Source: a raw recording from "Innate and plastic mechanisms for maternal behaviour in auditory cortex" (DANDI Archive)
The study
Mouse pups away from the nest emit ultrasonic distress calls, and virgin females can come to retrieve them while co-housed with a mother and litter. The authors imaged calcium in excitatory or inhibitory auditory cortex neurons of female mice during tones, pup calls and tempo-morphed calls. They ask how much cortical sensitivity to calls is innate and how experience and oxytocin shape it.

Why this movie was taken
It is one of many recordings in a series following co-housed virgins, tested for retrieval every 12 hours and imaged 24 h before, at and 24 h after first retrieval. This is mouse NV50 (C57BL/6), still classed as naive, 24 h before first retrieving. Pup calls with changed intervals between syllables were played; sound times are not stored. In vivo two-photon imaging of excitatory neurons, one grey panel; a cell brightens as calcium rises with firing. The indicator is not named. About 3.9 frames per second; 59 s clip from raw frames 755-988 of 1220, so its 0 s is not the recording's start. Three-frame running mean (0.8 s) and slight smoothing blur brief events; no motion or bleaching correction. Fixed contrast; scale not recorded; orientation may be rotated or mirrored. Not chosen for its content; may be uneventful.

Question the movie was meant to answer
Which excitatory neurons, if any, change in calcium while calls of different tempo are played, and how, at this stage of co-housing?

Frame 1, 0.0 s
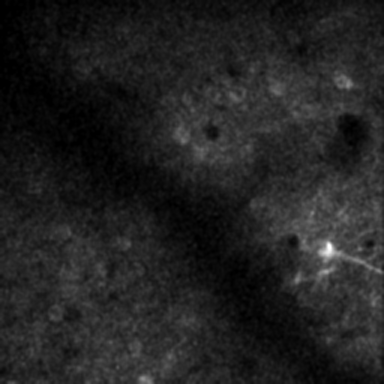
This is the auditory cortex of a virgin female mouse, where excitatory neurons receive sound-driven input through thalamus and local circuits while inhibitory neurons limit how long and how strongly they fire. Spikes open voltage-gated calcium channels, and calcium binding brightens the indicator; with common indicators the signal rises within a few hundred milliseconds and decays over about a second, so it reports bursts rather than single syllables. Pup calls come in rhythmic bouts, and the study asks which call tempos these neurons respond to and whether experience changes that. This recording probes the question a day before this female first retrieves.

At this moment most of the population looks quiet. A few somata stand out faintly as rings, as expected when indicator fills cytoplasm but not the nucleus, within a dim haze of neuropil, the mesh of dendrites and axons. A broad dark band crossing the tissue is probably the shadow of a surface vessel, and the small round voids are probably vessels in cross-section or unlabelled cell bodies. One neuron is far brighter, with a long process leaving its body; it may be firing, or simply hold more indicator or resting calcium. One frame cannot separate these; only a change over time can.

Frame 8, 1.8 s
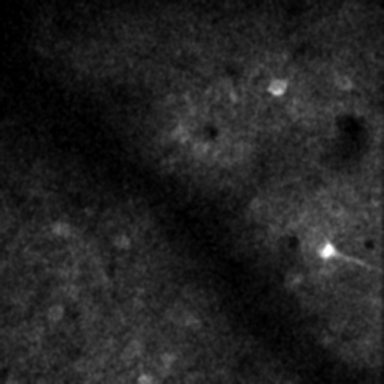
Two excitatory neurons probably fire bursts about a second apart. The bright neuron's soma brightens over the first half second along with its long process and finer dendrites, and is dimming by 1.8 s. This rise and partial decay favours spike-driven calcium entry over merely high indicator, settling much of the earlier doubt. Its dendrites fade before the soma; thin branches have more membrane per volume and clear calcium faster, and spikes can invade them from the soma. Fine processes and a ring-shaped cell elsewhere fade over the same half second, so a small focus shift could add to that loss, although the tissue as a whole looks much the same before and after.

A second neuron, across the field and faint at first, brightens strongly from about 1.0 to 1.3 s and stays bright, while its neighbours do not. That selectivity favours firing. Such sparse activity is typical of auditory cortex: in awake rats, a sound drives high firing rates in fewer than 5% of neurons at any instant [PMC2214813]. Without sound times, call-driven and spontaneous firing cannot be separated.

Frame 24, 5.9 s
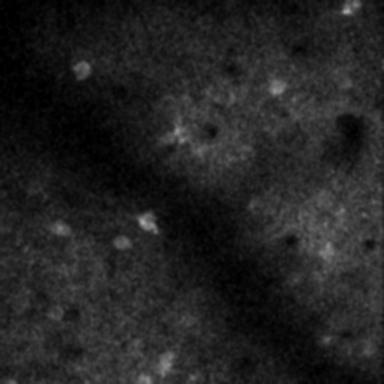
The active set turns over: the first neuron recovers, the second only partly, and others fire. The brightest cell dims steadily until, by 5.9 s, its soma barely exceeds the neuropil and its process is lost, so most of its earlier brightness was a calcium transient, not excess indicator. Its fall over two to three seconds is slower than the one-second decay I suggested; a large calcium load, a slow indicator or tapering spikes could explain this. The second neuron peaks near 2.6 s, drops, and then holds well above its starting level, so it probably keeps firing sparsely. A soma right beside it brightens from about 3 s, peaks near 4.4 s and fades by 5.9 s.

Across the vessel shadow, one soma brightens between 3.1 and 3.8 s, holds for nearly two seconds and then declines; another near the field's edge rises about then and stays bright longer. Between 5.1 and 5.9 s several widely separated neurons brighten, including two almost invisible before, while many neighbours and the vessel voids stay unchanged, favouring firing over a focus shift. Their near-coincidence suggests shared input, perhaps a call or a spontaneous network event, reaching only cells driven past threshold; without sound times, these remain indistinguishable.

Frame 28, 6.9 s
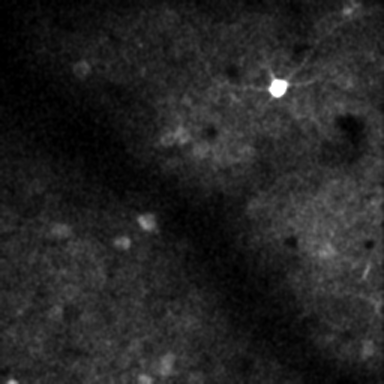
The second neuron, which began firing near 1.3 s and never fully recovered, now probably fires a strong burst. Its soma changes little until 6.1 s, brightens by 6.4 s and exceeds the display range by 6.7 s, so its true peak is hidden. Several dendrites light up around it, and more of their length is visible by 6.9 s. Spikes invading the dendrites from the soma could open calcium channels along them, though strong synaptic input could add calcium too. Invasion takes milliseconds, so this slower outward spread more likely reflects calcium building up with successive spikes, blurred by frame averaging.

Immediate neighbours barely change, which argues against a focus shift. A short process near a distant edge also appears at 6.7 s, followed by a fine branch, so another neuron with its soma out of view may be active at nearly the same time. Several cells active at 5.9 s dim, extending the turnover. Nearby inhibition could help keep activity sparse, but these neurons are not imaged.

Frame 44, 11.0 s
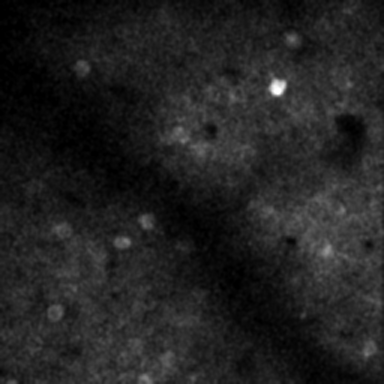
The strongly firing neuron is now recovering, first in its dendrites and later in its soma. Most of the dendrites fade by 7.7 to 8.2 s, while the soma stays above the display range until 10.2 s and only falls back into it by 11.0 s, unevenly bright. Thin branches probably clear calcium faster, as I suggested for the first neuron, while the soma's large load takes longer to pump out or unbind from the indicator. Continued spiking could also hold the soma up, and saturation hides whether it was already declining. The surrounding tissue does not change as the dendrites fade, so drift explains little of their loss.

Meanwhile a second loose group becomes active. One neuron across the vessel shadow has a small transient near 7.2 s, and from about 9.7 s it and another neuron there re-brighten after dimming, while a neuron near the bright cell emerges. A ring-shaped soma follows by 10.2 s, and another beyond the re-brightening pair becomes a little clearer. One cell beside the pair stays on its slow decline, which favours selective firing over a focus shift. Shared input is plausible again, but neither call-driven nor spontaneous activity can be excluded.

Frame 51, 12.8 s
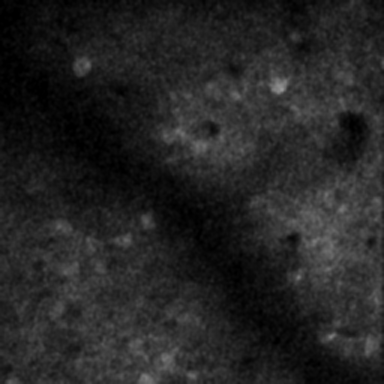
The strongly firing neuron is now clearing its calcium: its soma dims steadily from 11.0 s to a modest glow at 12.8 s, with no renewed rise. Strong spiking has therefore probably stopped or become sparse, leaving pumps and exchangers to lower calcium while the indicator unbinds. Like the first bright neuron, it takes a couple of seconds, as expected after a large load or with a slow indicator.

The second loose group also quiets: the pair across the vessel shadow fades, and a ring-shaped neuron beyond them disappears by 12.3 s. Another ring-shaped neuron nearly vanishes by then but returns by 12.8 s, as a process near the distant edge also brightens. Renewed firing is possible, but a small focus shift may contribute, because the texture around several cells changes and a void appears beside the lost ring. That makes these abrupt changes weaker evidence for activity than the bright soma's gradual decay.

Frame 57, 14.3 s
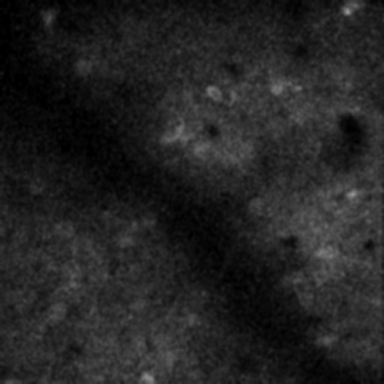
The imaged plane probably drifts slightly in depth here, so only part of the turnover can be read as firing. Between 13.6 and 14.3 s, a ring-shaped soma emerges near the formerly bright neuron, a faint cell appears beyond the vessel shadow, and compact bright spots appear near two edges. Over the same period the returned ring-shaped neuron fades, the cells across the shadow lose definition and the large void changes outline. Calcium cannot reshape a void, so a shift in depth is the simpler explanation for these joint changes.

Some activity is still likely. The formerly bright soma continues its gradual decline, consistent with calcium clearance without another strong burst. One compact spot brightens locally from 13.6 s and persists, possibly a dendrite or bouton filling with calcium, though it may simply have entered focus. A mesh of fine fibres clears and fades around 13.1 to 13.6 s, which could be brief neuropil activity or the same drift.

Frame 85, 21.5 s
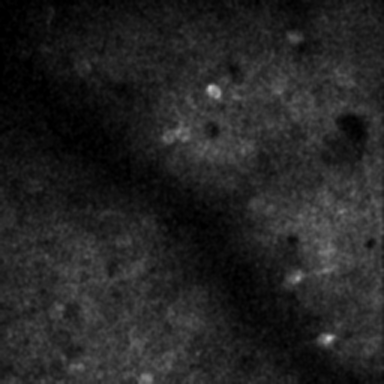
A new set of excitatory neurons takes over. The ring-shaped soma near the formerly bright neuron stays faint and slightly raised until about 16.4 s, sinks toward the neuropil by 17.2 s, then probably fires a strong burst: it is bright by 17.9 s and peaks near 18.9 s. It dims by 20.5 s, when its dark nucleus shows again, and then brightens a second time to about 21.2 s. This smaller rise before full clearance suggests renewed spiking rather than slow clearance alone. Nearby voids stay in place and its neighbours hardly change, so drift is a poor explanation.

Before that burst, the compact spot below the large void keeps brightening until about 16 s and then fades, which makes slow calcium accumulation in a small process likelier than a simple shift into focus. Across the field, two neurons beside the vessel shadow brighten by 19.2 s. One stays bright; the other dims at 20.2 s and brightens more strongly by 21.5 s, suggesting separate bursts. Two distant somata appear at 20.2 s and then fade, perhaps sharing brief input, though a thin ring beside the large void also appears then, so a focus shift may contribute.

The formerly bright soma nears neuropil level, completing its recovery. Call-driven and spontaneous firing remain inseparable.

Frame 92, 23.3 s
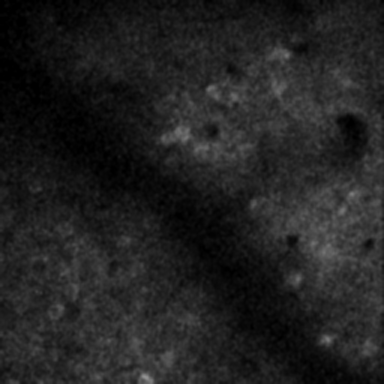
A fine neuronal process is probably carrying a brief calcium transient while the latest set of excitatory neurons recovers. Below the large void, the same spot that was lit around 14 to 16 s reappears at 21.8 s, peaks near 22.5 s with a thin branch leading toward the edge, and nearly vanishes by 23.3 s. It is much smaller than a soma and is probably a dendrite turning through the plane, though a bouton is possible. Its rise and fall take about 1.5 s, faster than the large somatic signals, as expected if a small volume clears calcium quickly.

The ring-shaped soma that burst twice holds its brightness to 21.8 s and then declines smoothly until it is faint by 23.3 s. The pair beside the vessel shadow also dims. The tissue around these cells hardly changes, so calcium clearance is the simplest explanation.

One distant soma finishes fading as its neighbour, the cell beside the formerly dominant soma that was active near 4.4 s, brightens from 22.0 s and is at its brightest by 22.8 to 23.0 s. Recurrence in the same cell, with the tissue otherwise steady, makes new firing likelier than drift.

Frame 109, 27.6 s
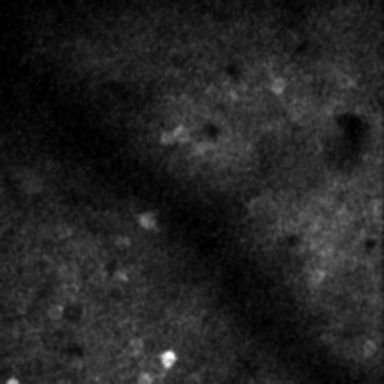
Another subset of excitatory neurons takes over, and one near the edge of the field probably fires two strong bursts. Its soma is lost in the neuropil at 24.1 s, is very bright by 24.8 s, dims through 26.9 s and climbs again by 27.6 s. Its calcium had not fully cleared before the second rise, so the new entry adds to what remained. The neuron that burst so strongly near 6.4 s also stirs: its soma brightens to a modest ring at about 25.3 s and fades over the next second, without visible dendrites, as expected for a few spikes rather than a long train.

A distant soma beyond the vessel shadow rises in small steps, peaking near 25.6 s before fading. The cell at the shadow's margin that fired near 6 s, unseen at 25.6 s, reappears with its stubby process at 26.1 s and stays bright. A thin ring beside the large void brightens at about the same time but largely fades by 27.6 s. The surrounding tissue does not change as they appear, so firing is likelier than drift in both.

The pair beside the vessel shadow has faded by about 24.3 s, after some two to three seconds of decline that fits calcium clearance. These staggered onsets argue against one shared drive, though different response delays remain possible.

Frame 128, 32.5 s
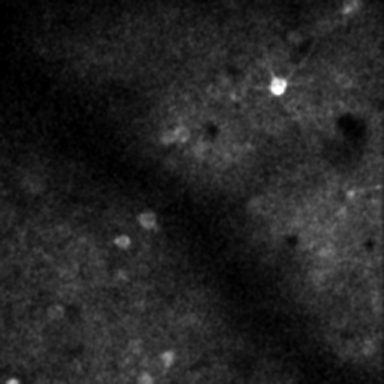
A relatively quiet spell ends in clustered activity from a few excitatory neurons. Until 31.0 s most active cells clear calcium, although the soma that burst twice does not simply recover: it brightens again from about 31.0 s, peaks near 31.5 s and is dimming by 32.5 s, probably a third, smaller burst on incomplete clearance.

The neuron above the large void, the same one that burst strongly near 6.4 s, is dim at 31.7 s and largely above the display range by 32.5 s, with two clear dendrites and fainter ones radiating from it. This probably reflects a rapid train of spikes invading the dendrites and opening calcium channels there; synaptic input may add calcium. Its neighbours and the void barely change, so drift is unlikely.

A process at the distant edge lights up earlier, by 31.7 s, as does a soma across the shadow that was also active near 4, 7 and 10 s; the shadow-margin cell, which had faded, re-brightens by 32.5 s. Below the void, the spot with a branch toward the edge reappears in the same place as at 22.5 s, so the same process is probably active again. Clustered onsets suggest partly shared input, from calls or spontaneous network activity.

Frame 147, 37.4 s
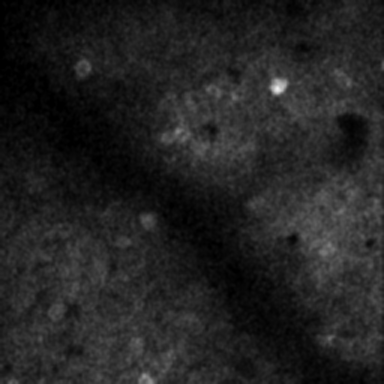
The strongly firing neuron keeps loading its soma with calcium and then begins to recover. Its soma, only partly above the display range at 32.5 s, is wholly above it by 33.3 s and stays there to 35.8 s, dims slightly by 36.6 s and clearly by 37.4 s. Continued spiking probably supplies the extra somatic calcium. Its dendrites fade by about 34.1 s, repeating the dendrite-first pattern of its earlier strong burst. The tissue around it does not change as they fade, so fast clearance from thin branches fits better than drift.

Across the vessel shadow, one neuron fades within about a second, whereas its shadow-margin neighbour stays bright, is slightly brighter near 35.3 s, and only then declines, so it probably keeps spiking. The spot below the void loses its branch by 33.3 s but flickers up again near 33.8 and 35.1 s before fading, which favours repeated activity in that process over one slow transient. The soma right beside the strongly firing neuron brightens between about 34 and 35.3 s and fades by 36 s, another brief recruitment next to a cell already loaded with calcium.

A distant ring-shaped soma, active several times earlier in the clip, stands out at 37.4 s; firing is plausible, but one time point cannot exclude drift.

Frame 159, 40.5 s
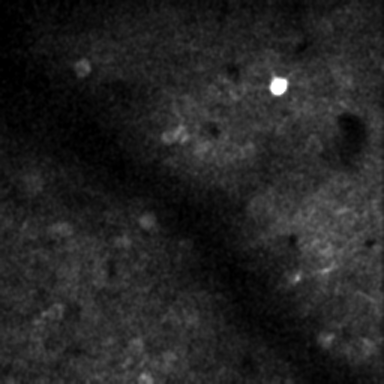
The strongly firing neuron probably fires again before clearing its calcium, its third strong burst of the clip. Its soma dips to about 37.6 s, recovers a little by 38.7 s, then exceeds the display range by 39.4 s and remains there to 40.5 s. New calcium adds to what remained, while saturation hides the peak. Only short stubs of dendrite show, fewer than in the bursts at 6.4 and 32.5 s. Weaker dendritic calcium entry is possible, but so is a slightly different depth.

The ring-shaped soma left uncertain at 37.4 s brightens to about 38 s, then fades gradually over the next two seconds while staying in place. That time course makes firing likelier than drift, although the tissue does shift slightly around 38 s.

By 40.5 s, a compact spot and a fibre light up together beside the vessel shadow, where a soma glowed around 19 to 23 s, with a fine fibre near the edge. This is not the spot below the large void, which stays dark. The paired brightening suggests that one neuron's processes are filling with calcium. A thin ring beside the void emerges at the same time and another ring-shaped soma loses its outline, so a little drift may contribute.

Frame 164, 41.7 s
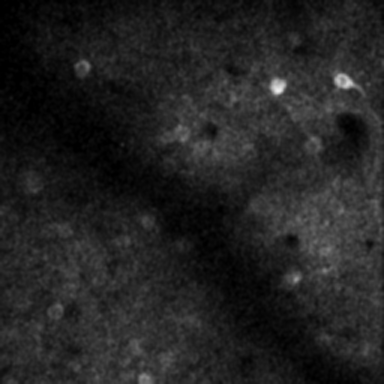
Two excitatory neurons near the large void probably fire in succession as the strongly firing neuron starts to recover. The thin ring beside the void brightens from 40.7 to about 41.2 s, shows a short process, then fades by 41.7 s. This brief rise and fall makes firing likelier than I allowed at 40.5 s. A neuron above the void, barely detectable at 41.2 s, is clear by 41.5 s and bright by 41.7 s, with calcium signal extending into a tapering process and its nucleus still dark. The void and the surrounding tissue hardly change during that rise, which favours a burst over drift.

The strongly firing soma falls back within range by 41.7 s, probably as spiking stops and calcium clears. The spot and fibre beside the vessel shadow brighten together to 41.0 s and then fade in step, as expected if both belong to one active neuron. Across the shadow a ring-shaped soma sharpens and a distant filled soma becomes a ring; a very small change of focus could explain these.

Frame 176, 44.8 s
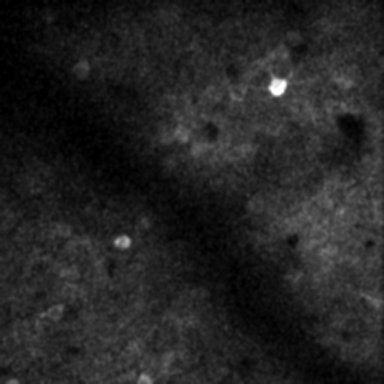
The strongly firing neuron recovers, then probably fires its fourth strong burst. Its soma declines to a modest glow by 44.3 s, as expected while calcium clears, then exceeds the display range across most of its area by 44.8 s. Two dendrite stubs and fainter branches light up with it, as at the 32.5 s onset, while the large void barely changes. This favours spikes invading the dendrites over drift and shows that dendritic calcium entry recurs. Bursts several seconds apart fit repeated call-driven input or spontaneous bursting.

The neuron above the void stays bright to 42.2 s, then drops steeply by 42.8 s and nears neuropil level by 44.3 s. Calcium clearance after a short burst is likely, though slight drift may steepen the loss.

Across the vessel shadow, the soma that also fired near 32 s re-emerges by 43.3 s, pauses, and brightens further to 44.8 s with its neighbours little changed, suggesting spiking that began before the strong burst. A fine process near the distant edge appears at 44.8 s.

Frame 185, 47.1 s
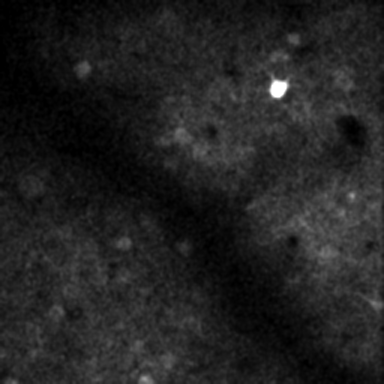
The strongly firing neuron keeps its calcium high after its fourth burst, while two neurons close to it join briefly. Its soma is wholly above the display range by 45.1 s and stays there to 47.1 s, so continued spiking and slow clearance cannot be separated. Its finer branches fade, but two dendrite stubs remain visible, a milder version of the dendrite-first recovery seen before.

The nearer of the two neighbours brightens slightly by 44.8 to 45.1 s, as it did near 4.4, 23 and 35 s; both are clear by 45.6 s, strongest around 46 s and dimmer by 47.1 s. Shared input or local excitation from the bursting neuron could recruit them, but the order of onset alone proves neither. The neuropil on this side of the shadow glows about a tenth brighter from 45 to 46 s and the large void partly fills in, while the tissue pattern stays the same. Diffuse activity in dendrites and axons above and below the plane is therefore likelier than drift, and it supports a shared input at this moment.

Across the vessel shadow, the soma that had been rising clears much of its signal by 46.1 s, suggesting its spiking stopped. The distant-edge process brightens with a fork, then fades by 47.1 s, a transient lasting about two seconds.

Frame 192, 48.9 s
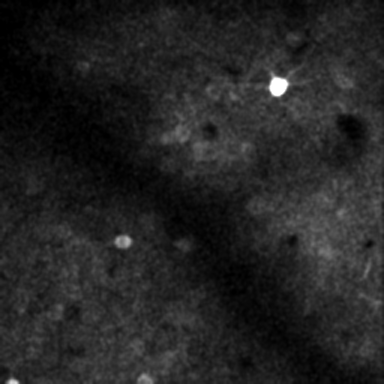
The strongly firing neuron probably fires again on top of its last burst while two other excitatory neurons start to fire. Its soma stays above the display range throughout and so cannot show the new spikes, but its dendrites, mere stubs at 47.1 s, reappear by 48.1 s and extend as long branches by 48.4 s. The tissue wobbles briefly near 47.2 s, yet by 48.4 s it matches its appearance at 45 s, when those branches were faint. Renewed spiking refilling the dendrites is therefore likelier than a change of depth, and late spikes, not only slow clearance, probably keep the soma bright.

The two neighbours that joined briefly fade over 47.6 to 48.4 s, and calcium clearance fits.

Across the vessel shadow, the soma that rose before 44.8 s brightens sharply from 48.6 to 48.9 s, its nucleus still slightly darker, while the cells around it barely change. This favours a burst. Another soma at the field's edge brightens in the same interval. Simultaneous onset in two separated cells suggests shared input, but cannot show whether calls drove it.

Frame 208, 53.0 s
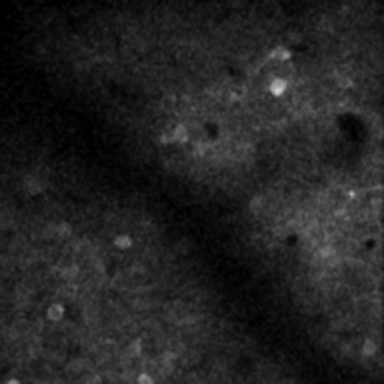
The strongly firing neuron finally recovers as the active set turns over again. Its soma stays above the display range to about 50.2 s, then falls back unevenly to a moderate glow by 53.0 s, so strong spiking has probably stopped and pumps are clearing a large load. Its dendrites, refilled near 48.4 s, are already lost by 49.7 s with the surrounding tissue unchanged, repeating the dendrite-first recovery.

Across the vessel shadow, the soma that had just begun firing peaks near 49.5 s and decays over two to three seconds, and the edge soma that started with it follows a similar course. This supports one burst in each. A neighbour brightens briefly around 50.2 to 50.9 s as that cell declines, while a ring-shaped soma farther off becomes a little clearer from 52.5 to 53.0 s, which could be weak activity.

At 53.0 s the soma beside the recovering neuron brightens again, now with a thin process, and the spot and branch below the large void return. Both have been active in the same places before and the void barely changes, so firing, perhaps from shared input, is likelier than a depth shift.

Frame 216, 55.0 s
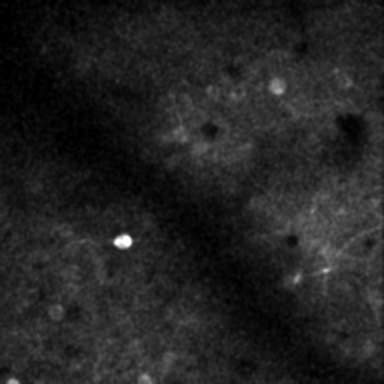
The excitatory neuron across the vessel shadow that burst near 49 s probably fires another strong burst while most other active cells keep clearing calcium. Its soma is modestly bright to 54.3 s, then exceeds the display range over much of its area by 54.8 s and stays there at 55.0 s, with a thin process now faintly visible. The soma was already in the plane and hardly moves, so a rapid spike train filling soma and branch with calcium is far likelier than drift. Adjacent cells do not brighten with it, again showing sparse recruitment, although the edge soma that fired with it near 49 s brightens modestly at about the same time.

The strongly firing neuron continues its decline without another burst. Its neighbour with the thin process peaks near 53.3 s and declines smoothly, looking ring-like at 54.3 s and lost by 54.8 s; the tissue is steady, so clearance is enough to explain this. The spot below the large void fades by 53.8 s.

The branched fibre and compact spot beside the vessel shadow, last lit near 41 s, emerge again by 54.8 s and strengthen by 55.0 s. Return of the same pair in the same places, with the surrounding tissue unchanged, favours renewed dendritic or axonal activity over a depth shift.

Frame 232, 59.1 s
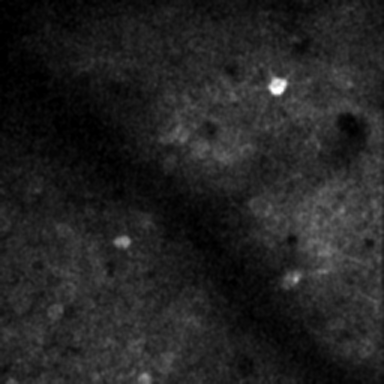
The strongly firing neuron above the large void probably launches a fifth strong burst as the clip ends. Its soma has sunk close to its resting level by 58.1 s, begins to brighten by 58.4 s and exceeds the display range over much of its area by 59.1 s, with two short dendrite stubs visible again. It holds its place and its neighbours barely change, so spike-driven calcium entry is far likelier than drift. The gap since its burst at 44.8 s is about 14 s, against 5 to 7 s before that and 26 s between its first two strong bursts, so its bursting is not strictly regular.

Across the vessel shadow, the cell that had just burst dims to 56.3 s, re-brightens by 57.1 s and fades again by 59.1 s, suggesting a smaller second burst on incomplete clearance. A tapering process near the shadow margin lights up at 57.1 s and fades over the next second, probably a dendritic transient. The fibre and spot beside the shadow fade, then return at 58.4 s; the tissue wobbles slightly near 57.9 s, but this is the third time the same pair has lit together, so repeated activity is likelier than drift.

Across the clip, activity stays sparse and staggered, but without sound times it cannot be assigned to call tempo.

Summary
In the auditory cortex of this female, excitatory neurons turn synaptic drive into spikes. Spikes admit calcium, which brightens the indicator, then pumps and exchangers lower it over seconds. Inhibition probably limits recruitment but is not imaged.

Activity is sparse and keeps changing hands. A neuron with a long process is bright at 0 s and near neuropil level by 5.9 s. Others follow, including a ring-shaped soma (18.9 s, again at 21.2 s) and an edge neuron (24.8, 27.6 and, more weakly, 31.5 s).

The neuron above the large void dominates. It is modestly active from 1.3 s and near 25.3 s, and bursts strongly about 6.4, 32.5, 39.4, 44.8 and 59.1 s; its dendrites refill at 48.4 s, so it probably fired again then beneath a soma still above the display range. Calcium clears between bursts, incompletely before 39.4 s. Across the vessel shadow, another neuron is repeatedly active, weakly near 4, 7, 10, 32 and 44.8 s and strongly near 49 and 54.8 s. Several other structures recur in place: a soma beside the dominant neuron (4.4, 23, 35, 46, 53 s), a process below the void (22.5, 32.5, 53 s) and a fibre and spot beside the shadow (41, 55, 58.4 s). The tissue shifts clearly only around 12.5 to 14.5 s, so drift explains few of the other onsets.

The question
This movie answers the question partly. It shows which excitatory neurons change: a minority, with staggered transients, most clearly the neuron above the void (modest at 12.8 s, beyond the display range at 32.5, 44.8 and 59.1 s) and one across the vessel shadow (49 and 54.8 s). Their somata stay in place while neighbours barely change, so firing is far likelier than drift. Rises take under a second to a few seconds, and decays one to several seconds.

It does not show whether calls or their tempo drove any of this. Sound times are missing, and averaging blurs syllable-scale responses. The dominant neuron also bursts strongly in another recording of this field during pure tones, so strong bursting in this cell is not special to pup calls. One naive session cannot show the effect of co-housing.

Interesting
1. One neuron bursts repeatedly, at irregular gaps of roughly 26, 7, 5 and 14 s. It could respond broadly to sound or burst spontaneously; its similar bursts during tones make a narrow preference for certain call tempos less likely. I am confident of the repetition, but not of its cause. Aligning the full recordings to sound times, with silent trials and randomised tempos, would test this.

2. Its dendrites vary between bursts: long branches show at 6.9, 32.5 and 48.4 s, mainly short stubs at 39.4 and 44.8 s, and at 59.1 s, where the clip ends during the rise. The surrounding tissue looks alike at 45 and 48.4 s, so depth alone is a poor explanation there; spike number, spike invasion or dendritic inhibition may differ. Confidence is moderate that the difference is real and low for its cause. Fast volumetric imaging with a structural marker, plus silencing of dendrite-targeting interneurons, would separate them.

3. The neuron across the shadow rises just before the dominant neuron at 32.5 and 44.8 s, but not at 6.4 or 39.4 s, and its own strongest bursts come elsewhere. Over this clip their onsets coincide no more than chance, whereas its onsets do match those of a soma at the field's edge, for example together at 48.9 s. Shared input to that second pair is plausible; confidence is moderate for the pairing and low for its cause. Lagged correlations over the full recording, aligned to sounds, would test it, and stimulating one cell while imaging the other would test direct influence.

